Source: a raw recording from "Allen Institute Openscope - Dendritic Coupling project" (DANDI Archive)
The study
The authors image layer 2/3 or layer 5 pyramidal neurons in visual cortex of awake, head-fixed mice, at two depths at once, to ask whether coupling between apical dendrites and cell bodies depends on how well visual input matches predictions. Mice are habituated to Gabor-patch sequences and natural movies, whose patterns are violated in later sessions.

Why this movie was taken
It is one recording of many, not chosen for what it shows, and may be uneventful; it has regular sequences only. Female mouse 698808 (Rbp4-Cre;Camk2a-tTA;Ai93), 92 days old, primary visual cortex; GCaMP6f in layer 5 pyramidal neurons brightens as calcium rises with activity. Left: nominal depth 13 µm, aimed at apical dendrites. Right: 349 µm, aimed at cell bodies. Contrast is fixed but set separately per panel; a bright cell can ghost at the same spot in the other panel. Blank screen 0 to 9.9 s, then 'rotate' Gabor sequences to 50.1 s (four 0.3 s images, 0.3 s blank, every 1.5 s). Mean running speed is 0 cm/s except 3 and -1 in the bins covering 22.5 to 27.5 s. Recorded at 9.5 Hz, motion-corrected and denoised by the authors; three raw frames averaged per frame (about 0.31 s), so single images are barely resolved. Scale not recorded.

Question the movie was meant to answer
Does activity in either plane change between blank screen and Gabor sequences, and is it related between the planes?

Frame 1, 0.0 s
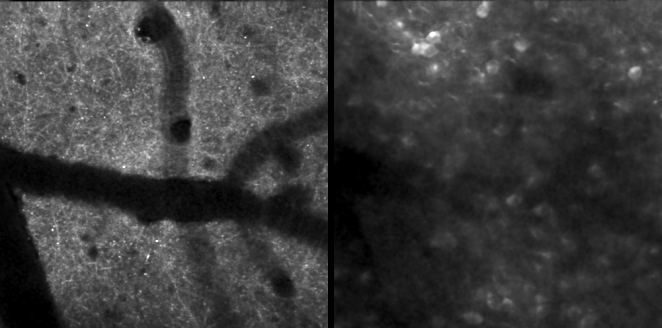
Layer 5 pyramidal neurons span the cortical column: the cell body receives feedforward and local input, while a long apical dendrite ends in a tuft in layer 1, where feedback and contextual signals arrive. In other work, strong tuft input can trigger dendritic calcium spikes that promote bursts at the soma, and backpropagating action potentials can carry somatic activity up to the tuft. The experiment asks how tightly the two compartments are coupled; here the Gabor sequences are only the predictable ones.

Near the surface, GCaMP6f fills a dense mesh of fine, beaded processes, consistent with tuft branches from many neurons, and unlabelled blood vessels run through it as dark trunks. In the deep plane, scattered cell bodies appear, several as rings because the indicator is largely kept out of the nucleus, with short lengths of neurite between them. A small cluster and a few isolated cells stand out. Large surface vessels probably shade parts of this plane, so dim regions need not be silent.

The mouse is stationary before a blank screen, so any activity now would be spontaneous. One frame cannot separate high calcium from strong expression, and no dendrite can be traced to its soma.

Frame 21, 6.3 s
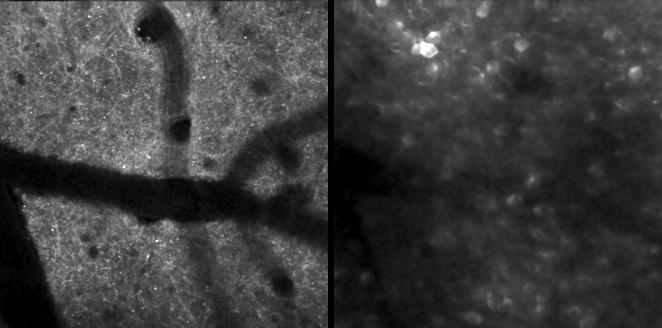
On the blank screen, sparse spontaneous events appear in the tuft layer, and the two strongest come together with a process in the deep plane. A few scattered tuft branch segments light up at 0.9 s. One set of branches beside the upper vertical vessel then peaks at 2.8 s, exactly as a short process beside the bright ring-shaped cell in the deep plane does. As both fade, a larger set arches around the vessel's bend and peaks at 3.5 s, now with a curved deep process just above that cell; most of this is gone by 4.1 s. Whole stretches of branch brighten together, which fits a dendritic calcium spike or a burst of backpropagating action potentials. Each deep process could be the trunk of the neuron whose tuft flares, although shared input would look the same, and imaging at this speed cannot tell which compartment led.

Somatic activity can also occur without a visible tuft event. A small cell in the middle of the plane brightens weakly at 4.1 s. One neuron in the bright cluster rises at 4.7 s, peaks at 5.0 s and climbs again by 6.3 s, its rim brighter than its nucleus, suggesting repeated or sustained firing. No tuft flare accompanies it. That does not show uncoupling, because its tuft may lie outside the field.

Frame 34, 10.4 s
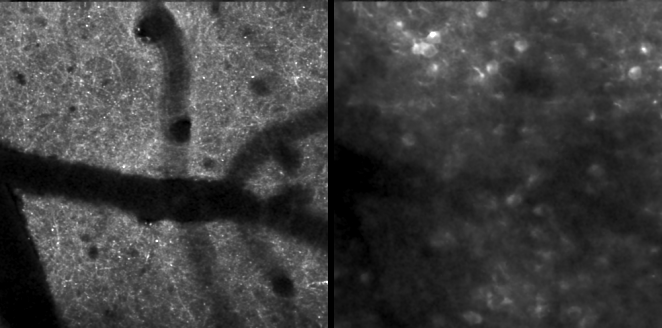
The Gabor sequence has just begun, and a few cells and branches are active in both planes about half a second later, without a field-wide rise. At 10.4 s a small, compact structure near the right edge of the deep plane, probably a cell body or thick dendrite, lights up, and a short neurite beside a ring-shaped cell brightens. In the tuft layer, separate branch segments flare near the right edge. These could be visually driven, but similar brief events occurred on the blank screen: a tuft segment at 6.9 s and a deep neurite at 9.1 s that had faded by 9.8 s. One onset cannot tell a response from chance.

The burst in the cluster neuron is over. Its signal stays high to 6.9 s, then falls over about two seconds until the rim and darker nucleus show again. That is slow for GCaMP6f after isolated spikes, so firing probably tapered off while calcium was cleared. No active branch can be matched to an active soma.

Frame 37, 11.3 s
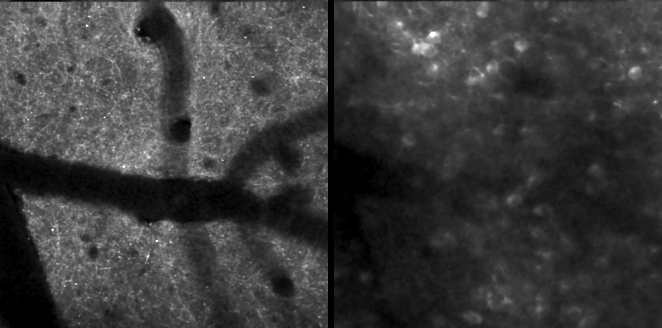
The activity around the first Gabor sequence is brief and is already subsiding by its last images. In the deep plane, the neurite beside the ring-shaped cell peaks at 10.7 s. As it dims at 11.0 s, a rounded structure touching it, probably a cell body, is brightest, then fades by 11.3 s. If they belong to one neuron, the lag fits a thin process with fast calcium changes joined to a larger, slower soma; it need not mean that the dendrite fired first. They could also be separate cells, or a slight focus shift could contribute. The compact structure near the right edge has largely faded by 11.0 s.

In the tuft layer, a small star-like set of branches near the right edge flares most at 10.7 s and fades by 11.0 s, while the lower segment at that edge also disappears. The timing overlaps the deep neurite's peak, but one coincidence cannot establish coupling, nor distinguish an onset response from spontaneous events. Most cells in both planes stay unchanged.

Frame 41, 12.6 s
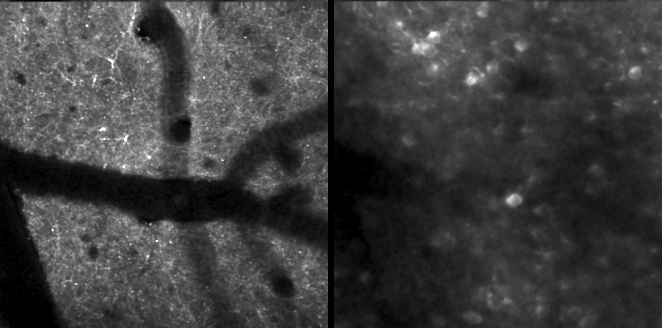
Both planes now become active together: within one frame (12.3 to 12.6 s), two cell bodies and a set of tuft branches jump from baseline. The rise is steep and bright, so each soma probably fired a burst. One is a cell in the middle of the plane, close to but distinct from the one that brightened at 4.1 s; the other is the soma beside the neurite that brightened earlier. That neurite stays near baseline now, which weakens the idea that it belongs to this soma.

In layer 1, branches left of the vertical vessel and a second group nearer the large horizontal vessel light up in connected stretches. They do not sit over the active somata, so ghosting is unlikely. Backpropagating spikes from one of these cells could explain the match, as could shared input to different neurons or chance.

The flare comes late in the second Gabor sequence, about 1.2 s after its onset, whereas the first round came at 0.5 to 0.8 s. It therefore does not establish a stimulus-locked response.

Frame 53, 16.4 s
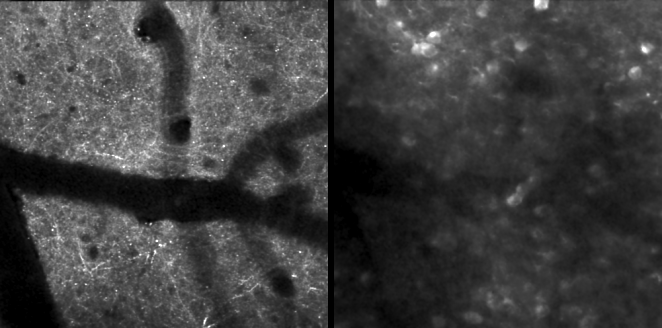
The middle soma and the tuft branches left of the vertical vessel become active together a second time, which makes them the best candidate so far for two parts of one neuron. After 12.6 s the tuft flare is near baseline within a second, while the soma declines more slowly. At 15.4 s, about 1.0 s into the fourth sequence, the soma jumps again and much the same branches light up in the same frame: the star-like fork and the short segments nearer the horizontal vessel. The soma beside the neurite stays silent this time, so it is a weaker partner. In other layer 5 neurons of this area, almost every tuft event is also seen at the soma, and branches of one tuft brighten together (PMC6974354), which fits this repeat. Shared input to two neurons is not excluded.

Other cells follow. A soma at the top edge turns on at 15.8 s, in the blank between sequences, and stays bright. A small cell near the right edge rises by 16.1 s and peaks at 16.4 s, as a different and more scattered set of tuft branches flares, mostly below the horizontal vessel. Their spread suggests several neurons sharing input, or one wide tuft. As the middle soma dims, the body touching it brightens; this may be a dendrite or a neighbouring cell. The third sequence had no comparable tuft event, so the response is not fixed.

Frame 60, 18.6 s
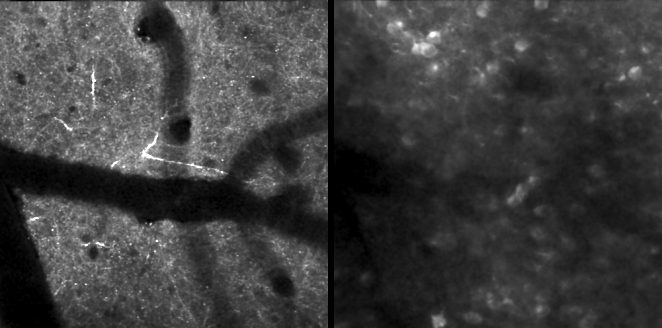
One tuft, or a few at once, becomes strongly active as the sixth sequence ends. In layer 1, a forked dendrite beside the vertical vessel brightens faintly at 18.3 s, most at its branch point, then all its limbs jump by 18.6 s. Separate segments on both sides of the horizontal vessel light up with it, so they may be branches of one neuron joined outside the plane. Such a steep, multi-branch rise fits a dendritic calcium spike or a burst of backpropagating spikes.

A soma near the bottom of the deep plane also appears at 18.6 s. It is a candidate partner, but averaging and slower somatic calcium prevent any claim about which led.

The earlier scattered activity moves through other branches, peaking at 17.0 s left of the vertical vessel while a small central deep structure flashes; both have faded by 17.6 s. The new flare comes about 1.2 s after sequence onset. The tuft events at 12.6 and 15.4 s also came late in a sequence, but in a different branch set, and the flare at 16.4 s came earlier, so a link to the late images is possible without being established.

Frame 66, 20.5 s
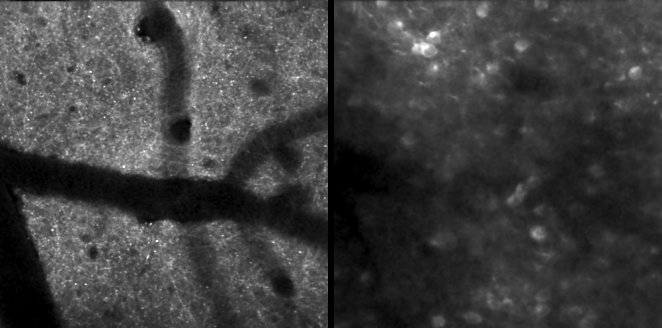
The tuft event ends as a unit. The forked dendrite and the separate segments across the horizontal vessel stay bright to 18.9 s, when another short segment joins them, then drop to about half by 19.2 s and are nearly gone by 19.5 s. This shared rise and fall strengthens the case for one neuron, or a few firing together. The quick decay suggests that the spiking stopped and thin branches, with much membrane per volume, cleared calcium fast.

The soma near the bottom of the deep plane follows a slower course: it doubles between 18.6 and 18.9 s, while the tuft is already at its plateau, and is still at nearly half its peak at 19.5 s. Slower rise and decay in the soma than in dendrites is usual for one layer 5 neuron (PMC6974354), so this soma remains a good candidate, but one shared event does not prove the link.

During the seventh sequence, only a short branch by the bend of the vertical vessel brightens clearly, peaking at 19.5 s, so the strong tuft flare did not repeat. In the blank that follows, a ring-shaped soma below the central elongated structure turns on at 20.2 s and rises by 20.5 s, without a tuft flare in view.

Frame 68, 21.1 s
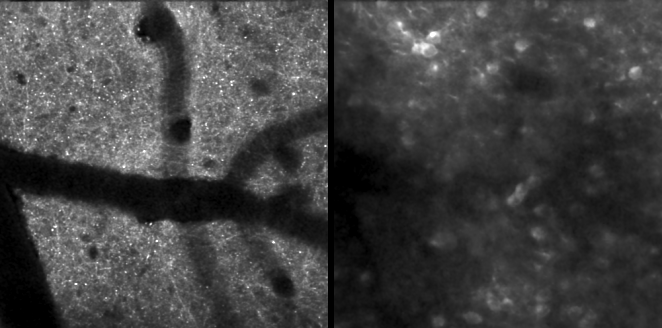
About 0.7 s into the eighth sequence, activity passes to a different cell body, while the imaged depth itself appears to shift. In the deep plane, a soma near the upper right edge starts to rise at 20.8 s, peaks at 21.1 s and drops quickly, probably after a short burst. The ring-shaped soma below the central elongated structure, which peaked at 20.5 s in the blank, fades at first but flickers up again at 21.4 s, so its firing probably resumed briefly within the sequence.

Many puncta become brighter across layer 1 from 20.8 s, all over the field and in step, without the connected branches of the 18.6 s flare. The deep plane changes its fine texture at the same time. This is best explained by a small axial shift of the brain that brings a slightly different set of spines, boutons and thin branches into focus, and it should not be read as a wave of tuft activity. Branches absent from view from now on may be out of focus rather than silent.

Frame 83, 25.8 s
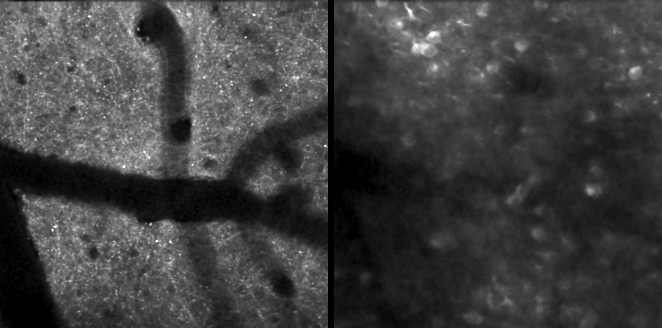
Activity keeps moving between a few neurons rather than recruiting the population. The upper right soma active at 21.1 s is already dim by 22.1 s. A faintly ringed cell near the right side of the deep plane rises at 23.0 s, late in the ninth sequence, and peaks at 23.3 s. Its dark nucleus reappears as it dims through 25.8 s, consistent with a burst followed by slow calcium clearance.

A soma to the lower left peaks at 23.6 s, as do short tuft segments near the right edge, so these may share input or belong together. A thick process at the deep plane's top edge flashes at 24.3 s without a matching tuft flare. The ring-shaped soma below the central structure reactivates at 24.6 s and peaks at 24.9 s, around the blank before the eleventh sequence; a thin tuft branch near the upper right edge brightens only at 25.2 s, as that soma is already fading, so a link is unlikely. Another right-side soma then turns on at 25.5 to 25.8 s, beside active neurites above the bright cluster.

The mouse shows slight wheel movement in this period, which could reflect a shift in arousal, but no obvious population burst follows. Varied partners and timing still argue against a fixed sequence response.

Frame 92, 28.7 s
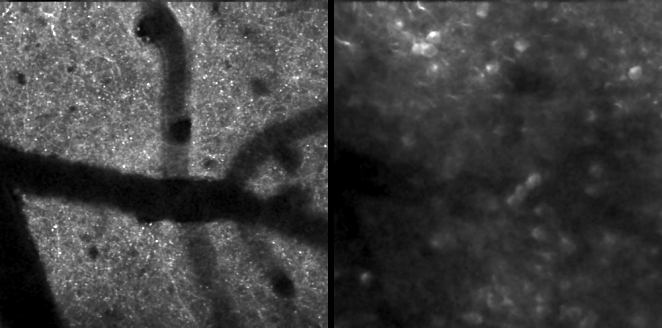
Different cells keep taking turns, and activity within the central elongated structure separates in time. Its middle body, the one that brightened at 16.7 and 18.3 s, jumps at 27.1 s, about 0.7 s into the twelfth sequence, and is back near baseline by 27.7 s; its upper end then brightens at 28.4 to 28.7 s. The lower end, which burst at 12.6 and 15.4 s, stays quiet. It now looks like a chain of rounded bodies, so it is probably several neighbouring neurons bursting independently rather than one process, though local calcium signals within a single dendrite remain possible.

The right-side soma active at 25.8 s has faded by 26.5 s, when a short tuft segment left of the vertical vessel flashes without a new somatic burst. A lower left soma turns on at 28.4 s. At 28.7 s, tuft branches at the upper left flare together with two deep structures: a thick process at the top edge and a neurite at the left edge. Either could be the trunk of a neuron whose tuft is flaring, but shared input is equally plausible. Both sequences contain activity at 0.5 to 0.8 s, yet in different cells.

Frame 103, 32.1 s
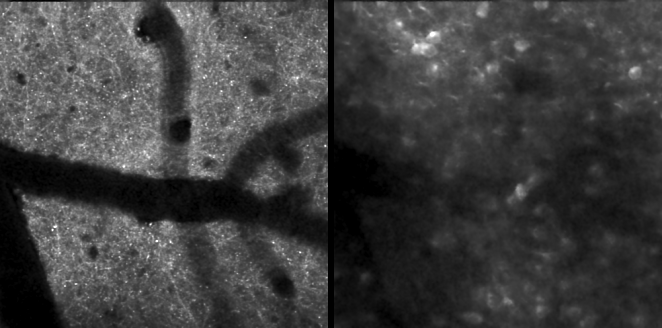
Cell bodies keep bursting one after another, with a single weak tuft event among them. The upper-left tuft flare, the left-edge neurite and the top-edge process are gone by 29.3 s. At 31.5 to 31.8 s two of those upper-left branches brighten again, and so does the top-edge process, but not the left-edge neurite. This makes the process the better candidate partner for that tuft.

In the blank after the thirteenth sequence, a soma below and right of the central chain turns on at 29.3 s, peaks at 29.6 s, then fades over about a second, as expected when calcium clears slowly from a cell body. A top-edge soma is bright at 29.3 s, and other deep structures flash more briefly, including an irregular patch left of the chain at 29.9 s and one to its right at 30.9 s; these may be dendrites or cells partly out of focus.

The chain's middle body brightens weakly at 29.9 s and strongly at 32.1 s, as the fifteenth sequence ends, while its ends stay dim. It is the body that burst at 27.1 s, again late in a sequence and again without its neighbours, which supports separate neurons in the chain. No comparable tuft flare accompanies this burst, though its tuft may lie outside the field.

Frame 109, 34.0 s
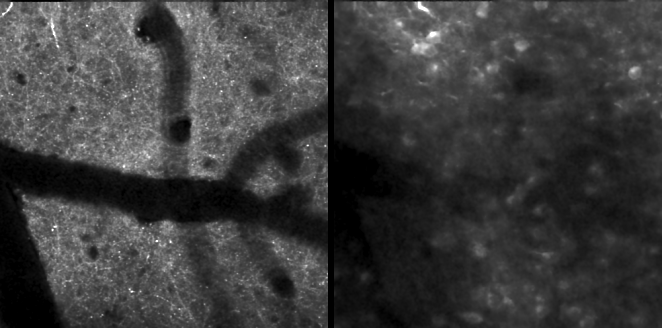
Both planes become active together twice. About 0.7 s into the sixteenth sequence, at 33.1 s, a soma in the lower right of the deep plane bursts as a short tuft branch lights up just above the horizontal vessel. The branch fades by 33.7 s, while the soma dims more slowly and is near baseline at 34.0 s. This fits fast and slow compartments of one neuron, but shared input would look the same.

By 33.7 s, around the blank before the next sequence, the thick process at the deep plane's top edge rises steeply with the long tuft branches at the upper left. All remain bright at 34.0 s. This is their third joint event, after 28.7 and 31.8 s, and the strongest in both planes, so the process is probably the apical trunk of the neuron that carries these branches. Its offset from them argues against ghosting. The match is not perfect, since a process at about the same place also flashed at 24.3 s with these branches dark, when they may have been slightly out of focus or reached only weakly. Thin lower tuft branches and another deep soma also brighten at 33.7 s, so several neurons may be involved.

The chain's middle body is quiet again by 32.8 s.

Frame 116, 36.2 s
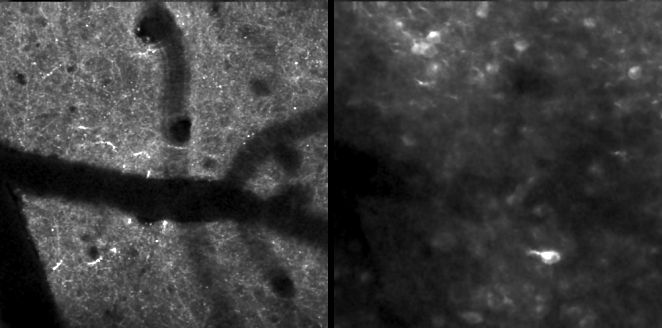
One layer 5 neuron now bursts in two consecutive sequences, each time close to a flare in the tuft layer. In the deep plane, a soma and the tapering process attached to it brighten together at 34.7 s, dim by 35.3 s, then rise more strongly at 36.2 s. Both jumps come about 0.8 s into a sequence (the seventeenth and eighteenth), so a visual drive is more plausible here, but two trials do not prove it.

The tuft flares differ. A forked dendrite left of the vertical vessel starts the first at 34.4 s, peaks at 34.7 s and is gone by 35.3 s; a thin deep neurite left of the soma rises and falls as quickly and matches it better than the soma does. The second flare starts near that vessel's bend at 35.9 s, with a small deep neurite near the right edge, and spreads by 36.2 s to branches on both sides of the horizontal vessel. Hardly any branch is common to the two flares. Because the branches of one layer 5 tuft usually brighten together (PMC6974354), at least one of the flares probably belongs to other neurons.

A neurite below the bright cluster flares from 35.0 to 35.9 s without tuft activity of its own. The top-edge process and upper-left branches decline together from 34.4 s, keeping them a likely pair.

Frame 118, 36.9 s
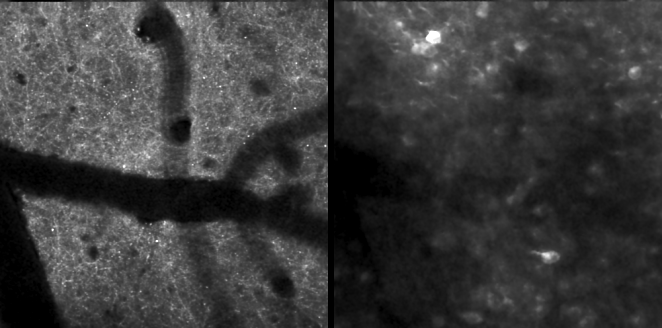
The neuron that burst with the tuft flare is now clearing calcium, while a different cell takes over without the tuft. The flaring tuft branches have mostly collapsed by 36.6 s and are gone at 36.9 s. The soma falls more slowly, and its rim and darker nucleus show again while its attached process stays visible. This fits thin branches clearing calcium faster than a cell body, but so many tuft branches fading together need not all belong to this neuron. A small neurite near the right edge of the deep plane fades as quickly as the tuft, so it is also a possible partner.

One soma in the bright cluster, near baseline at 36.6 s, jumps by 36.9 s, probably with a strong burst. It rises around the blank between sequences, unlike the previous neuron's two bursts late in a sequence. No tuft branch brightens with it, so any linked tuft is silent, outside the field or not yet visibly active.

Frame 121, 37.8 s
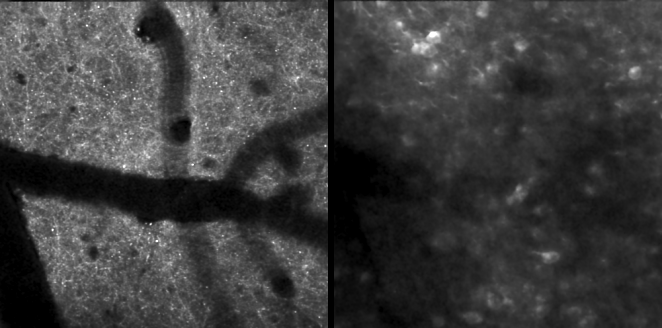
The neuron with the attached process does not burst a third time. It had fired about 0.8 s into the previous two sequences, but at 37.8 s, about 0.9 s into the nineteenth, its soma and process are still dimming. The repeat is therefore not a fixed response; variable excitability, adaptation or chance could explain the miss.

The cluster soma was brightest at 36.9 s and falls steadily through the sequence until its outline looks uneven again, so its burst probably ended near sequence onset and calcium is now being cleared.

The central chain instead becomes active between 37.5 and 37.8 s. Its middle body rises most, its lower body slightly, and its upper end stays dim, again fitting neighbouring neurons with partly separate activity. The middle body's strong rises so far, at 16.7, 18.3, 27.1, 32.1 and 37.8 s, all fall roughly 0.8 to 1.4 s after a sequence began, and it never burst on the blank screen. That makes it a better candidate for visual drive by the later images than the neuron with the attached process, although it skips many sequences and also has weaker rises at other phases. No connected tuft flare accompanies this rise, so any tuft partner is quiet or out of view.

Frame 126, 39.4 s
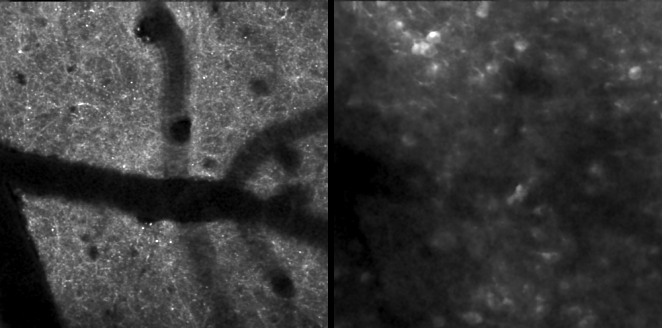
Layer 1 produces two brief dendritic events in different branch sets, one as the nineteenth sequence ends and one within the twentieth. At 38.1 s, short segments and spots below the horizontal vessel flare together with a branch beside the lower end of the vertical vessel. Most are gone by 38.4 s, so this was probably a short burst in one neuron or a few firing together. At 38.8 s, about 0.4 s into the next sequence, a curved dendrite and its neighbours left of the vertical vessel light up with segments near the top edge. They stay bright at 39.1 s, then fade together by 39.4 s, as expected for connected tuft branches or shared input.

In the deep plane, nothing visibly bursts with the first event. During the second, a small patch left of the chain rises and falls with the branches, peaking at 39.1 s, and is the closest match. The chain's middle body, dimmer at 38.4 s, also brightens again at 39.1 s, late in the first half of the sequence, but its previous rises had no such tuft flare. The soma with the attached process is nearly back to baseline and again fails to burst.

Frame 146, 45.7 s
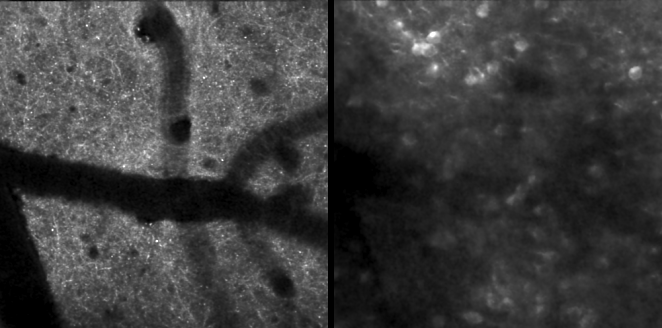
A tuft event first seen on the blank screen now returns with the same deep partner. At 40.3 s, about 0.4 s into the twenty-first sequence, four branches beside the upper vertical vessel shine together, peak at 40.7 s and are nearly gone by 41.6 s. They are almost exactly the branches that flared at 2.8 s, and the short deep process beside the bright ring-shaped cell rises, peaks and fades with them on both occasions, the second being stronger in both planes. Branches and process have no other strong event. They are therefore probably parts of one neuron, seen in tuft and trunk; the first event had no visual stimulus, so it does not need one. One branch overlies the process but the rest do not, and they leave no ghost below. A deep patch left of the chain and then the chain's middle body (41.0 s) also flash.

Layer 1 then stays mostly quiet while activity passes between deep structures: a left-edge soma at 42.5 s, a curved process near the upper right at 43.5 s with a small tuft branch at the vessel's bend, a right-side soma at 44.4 s and a compact structure near the top edge at 44.8 s. At 45.1 to 45.4 s the forked neurite brightens, and at 45.7 s the soma touching it, repeating their order at 10.7 and 11.0 s. The lag again fits a thin process and a slower soma.

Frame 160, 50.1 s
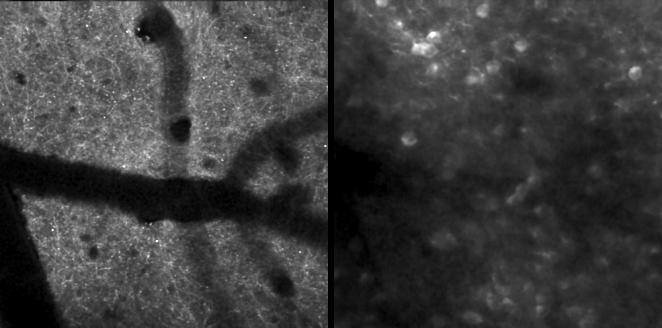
Activity in both planes overlaps several more times before the recording ends with isolated somata. At 46.6 s a process above the bright cluster flares as short tuft segments near the right edge brighten. From 47.0 to 47.3 s, around the end of the twenty-fifth sequence and the blank, a curved process near the bottom of the deep plane flares with tuft branches on both sides of the horizontal vessel, and all have collapsed by 47.9 s. The process is probably a dendrite, and the matched fall makes it a plausible partner of those branches, though shared input would look alike. The chain's middle body also brightens.

Other tuft segments then take over. At 47.9 to 48.2 s a wide set left of the vertical vessel and below the horizontal one lights up with a small deep patch; some of its lower segments had flared at 16.4 s, but with other deep partners. A long branch at the lower left follows at 48.5 s with no bright somatic burst. A ring-shaped soma on the left of the deep plane rises at 49.5 s, during the last sequence, peaks at 49.8 s and is already falling at 50.1 s while layer 1 is quiet.

Overall, event activity stays sparse during blank and Gabors alike. Two or three tuft branch sets recur with the same deep partner, which supports coupling within single neurons, while any visual drive is weak and late within the sequence.

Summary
Layer 5 pyramidal neurons receive input at the cell body and at a tuft in layer 1; in other work, tuft calcium spikes and backpropagating action potentials link the two. Here a few cells and branch sets are active at a time, with no obvious population burst. On the blank screen, tuft branches flare at 2.8 and 3.5 s, each with a deep process, and a cluster neuron bursts from 4.7 to 6.3 s without a tuft. During Gabors, activity passes between different cells, but some combinations return. One soma and the same tuft branches brighten together at 12.6 and 15.4 s. The 2.8 s branches and their deep process return at 40.3 to 41.0 s. Upper-left branches and a top-edge process share events at 28.7, 31.8 and 33.7 to 34.0 s. A strong forked tuft event at 18.6 s comes with a slower soma. Other events stay in one plane (36.9, 38.1 and 49.8 s). From about 20 to 35 s a small axial shift changes which puncta are in focus.

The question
The movie answers this partly. The amount of event activity does not clearly change when Gabors begin: the active area is only slightly larger than on the blank in either plane, well within chance, and the blank lasts just 9.9 s. A weaker effect does follow the sequences. Background brightness in the tuft plane swings by about 2% with each 1.5 s cycle, usually higher at 0.6 to 1.2 s than at onset (21 of 26 cycles); it is nearly absent on the blank and in vessels, so screen light does not explain it. The deep plane shows a similar but less certain swing (17 of 26), and its bursts tend to start about 1 s after onset. This is probably pooled late visual drive, although stimulus-locked movement is not excluded, and a recording from another mouse did not show the late timing. No cell responds to every sequence.

The planes are related. Their active areas rise and fall together frame by frame (correlation about 0.45, against at most 0.26 when one is shifted by whole sequences). Two tuft sets each have one deep partner that shares both of their strong events (correlations 0.95 and 0.89). They are probably single neurons, as expected from sparsely labelled layer 5 cells, where almost all tuft events are also seen at the soma (PMC6974354). No branch can be traced to a soma, so shared input remains possible.

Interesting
1. The repeated pairs at 2.8 and 40.7 s, and at 12.6 and 15.4 s, look like tuft and trunk or soma of the same neuron (moderately sure). The first pair is active both without and with a visual stimulus. Alternatively, different neurons share a strong input. A z-stack tracing branch to soma, or longer recording to count joint and solitary events, would decide.

2. The middle body of the central chain bursts at 16.7, 18.3, 27.1, 32.1, 37.8, 39.1, 41.0 and 47.0 s, roughly 0.8 to 1.4 s after sequence onset, and never on the blank, while its neighbours burst at other times. It may prefer a later image in the sequence (low to moderate confidence, since it was picked after the fact and skips many sequences). More blank time and reordered images would test this.

3. Tuft events fall to between 5 and 26% of their peak within about 0.6 s, whereas most somata keep more, up to 80%. Slower kinetics in the soma than in dendrites are known (PMC6974354). Thin branches may clear calcium faster, or somata may fire longer (confident in the trend, unsure of the cause). Faster imaging of traced neurons with somatic electrical recording, comparing decay after known spike numbers, would separate these.

